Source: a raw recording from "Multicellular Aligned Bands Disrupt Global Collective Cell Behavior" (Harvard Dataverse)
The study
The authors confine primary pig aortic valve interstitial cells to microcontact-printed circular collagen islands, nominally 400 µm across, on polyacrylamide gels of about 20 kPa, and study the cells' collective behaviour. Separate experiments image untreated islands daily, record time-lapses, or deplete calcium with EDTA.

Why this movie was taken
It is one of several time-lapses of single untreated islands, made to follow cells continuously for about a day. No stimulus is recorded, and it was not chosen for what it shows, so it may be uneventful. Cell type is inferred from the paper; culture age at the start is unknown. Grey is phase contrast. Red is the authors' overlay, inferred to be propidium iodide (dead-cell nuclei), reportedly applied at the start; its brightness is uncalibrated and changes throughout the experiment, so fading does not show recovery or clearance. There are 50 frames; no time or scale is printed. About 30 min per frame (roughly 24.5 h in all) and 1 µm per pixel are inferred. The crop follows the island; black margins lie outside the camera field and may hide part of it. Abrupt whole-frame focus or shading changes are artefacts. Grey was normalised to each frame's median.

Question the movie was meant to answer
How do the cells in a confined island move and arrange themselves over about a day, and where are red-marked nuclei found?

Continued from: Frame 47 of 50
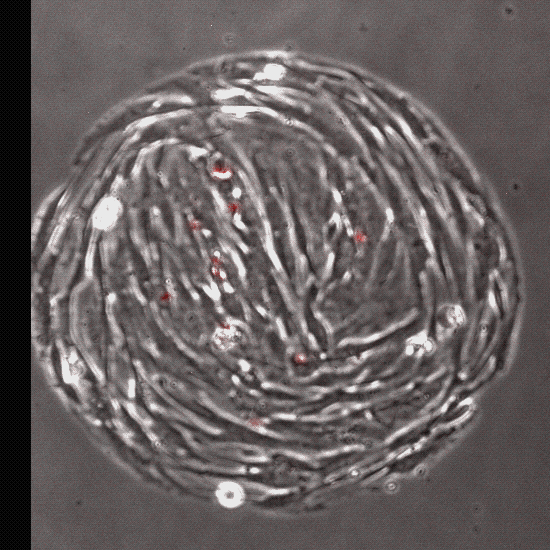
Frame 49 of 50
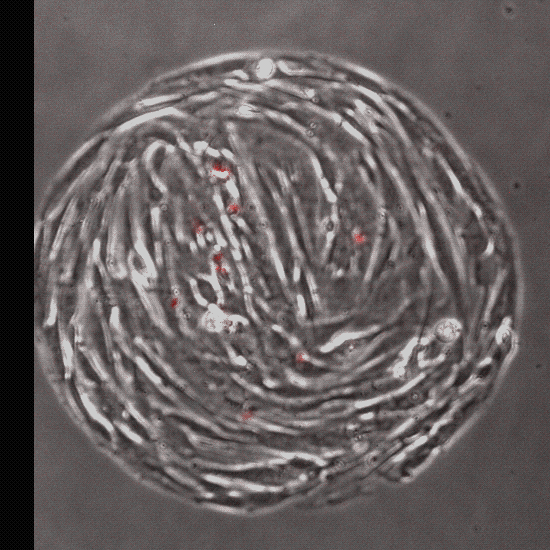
The outer band completes another clear division. At the bottom rim, the round cell becomes two touching lobes, then both flatten along the edge within about an hour, as expected for cytokinesis and respreading. The upper-left band cell also gives way to aligned cells, but within one frame and without a visible pair. A bright doublet in the fan's right half respreads just as quickly, while an oval ring in the left interior and a rounded cell at the right rim are new candidates.

The upper rim sphere stays rounded and moves only about 10 µm. The band's counterclockwise flow slackens too and is no longer clear in every sector. The upper-left edge is now smooth, supporting reversible notching.

About ten marks remain inside the rim, mostly shifting under 20 µm. The left-interior mass moves about 15 µm upward, with processes framing a small gap and faint, scattered signal; this could be a dying cell or live neighbours around debris. Where fan cells met in a narrow fork, the junction loosens above the sweeping lower arcs, suggesting the interior still rearranges within a stable overall pattern.

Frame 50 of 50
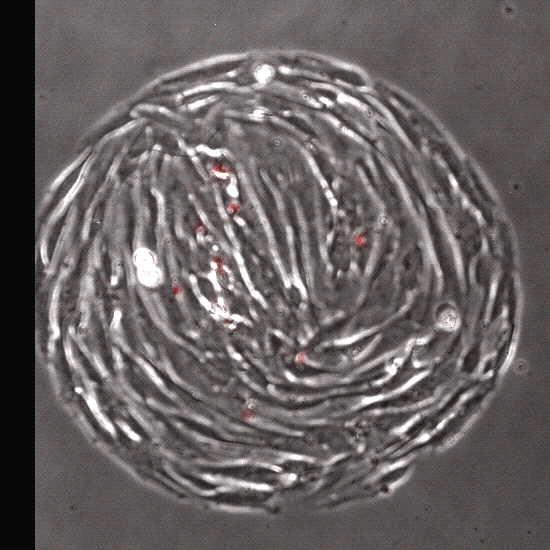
The island ends still dividing, with a clear split in the left interior: the oval ring noted half an hour ago is now two touching, equal lobes stacked along the fan's local axis, as expected for cytokinesis. In other cells, adhesions and retraction fibres kept through rounding help orient the spindle along the earlier long axis (PMC7521479), so daughters here could respread without breaking alignment. The rounded right-rim cell has flattened into the edge without a visible pair, while the upper rim sphere stays round. The hooked arch above the fan's left half has come apart into straight cells, though sharper focus adds some of this detail.

About ten marks remain, all but motionless inside the rim apart from one that climbs about 15 µm. The left-interior mass spreads into a branched network around faint signal, favouring live cells around debris. A faintly reddish speck outside the right rim could be shed debris.

Over the day, then, cells divide, jostle and locally realign within a lasting band and fan, while band cells circulate counterclockwise through about 40° of arc past a nearly stationary interior. Persistent marks are interior; rim death remains tentative.

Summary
Valve interstitial cells fill a collagen island and cannot spread beyond it, so alignment with neighbours and with the edge shapes the sheet. From the start, elongated cells form a circumferential band around a fan of interior domains that meet near the centre. This pattern lasts the full 24.5 h or so while individual cells change.

The band is not still. Its cells creep counterclockwise around the whole rim, on average 5–6 µm per hour, or about 40° of arc over the day. The fan inside hardly turns, so the sheet shears between edge and core.

Cells repeatedly round up, sometimes on retraction fibres, split into paired lobes and flatten within about an hour, as expected for mitosis. Divisions appear by 3.5 h, are frequent in the band around 5 h, and continue in both band and interior to the end. Chromosomes were not seen, and many rounded cells gave no clear pair.

Marked nuclei are jostled locally, sometimes in opposite directions. Local bends loosen and re-form, and rim notches open at 22 h and fill by 23 h. The propidium iodide signal fades steadily, is gone by 10 h and is back by 12.5 h; sister islands lose theirs by the same frame, so this is not clearance.

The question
The movie answers this partly. Arrangement is clear: a circumferential band surrounds an inward-pointing fan in frames 1, 18, 28, 40 and 50. Movement is a persistent counterclockwise flow in the band, around an interior that mostly shows division, respreading and short shifts. Rounded cells that slide along the rim go the same way. Single live cells were not tracked, so layered flow could be missed.

Twelve presumed dead nuclei lie inside the band at frame 1, with a cluster in the upper interior. Twelve return after the dye gap, nine within about 20 µm of a last-seen position, and about ten remain at frame 50, mostly in the left half. Faint marks near the right rim (about frames 32–44) are tentative, and uncalibrated dye cannot give a death rate or show where later deaths occurred.

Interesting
First, the edge circulates around a nearly fixed core. Rotation of confined epithelia is well known (PMC4686989), but here only the band flows. Flow along the aligned rim while defects and matrix pin the fan is my guess. I am confident of the flow in this island; a sister island showed rim streams in both directions and no net circulation. Tracking labelled nuclei in many islands would show whether the direction is biased.

Second, confluent cells keep dividing, and daughters often separate along the local cell axis or the rim, perhaps because retained adhesions orient the spindle. I am fairly confident of division, less so of its orientation. Nuclear and tubulin reporters could measure spindle angles, and z-stacks could show whether the sheet thickens.

Third, marked nuclei persist for a day among living cells, so corpses are probably cleared slowly. Continuous viability imaging with a phagocytosis reporter would test this. Apoptosis contributes to calcification in other valve-cell cultures (PMC10778193), so calcium staining would be worthwhile. The marks cluster in the fan's left half; whether stress at orientation defects promotes death is speculative from one island.

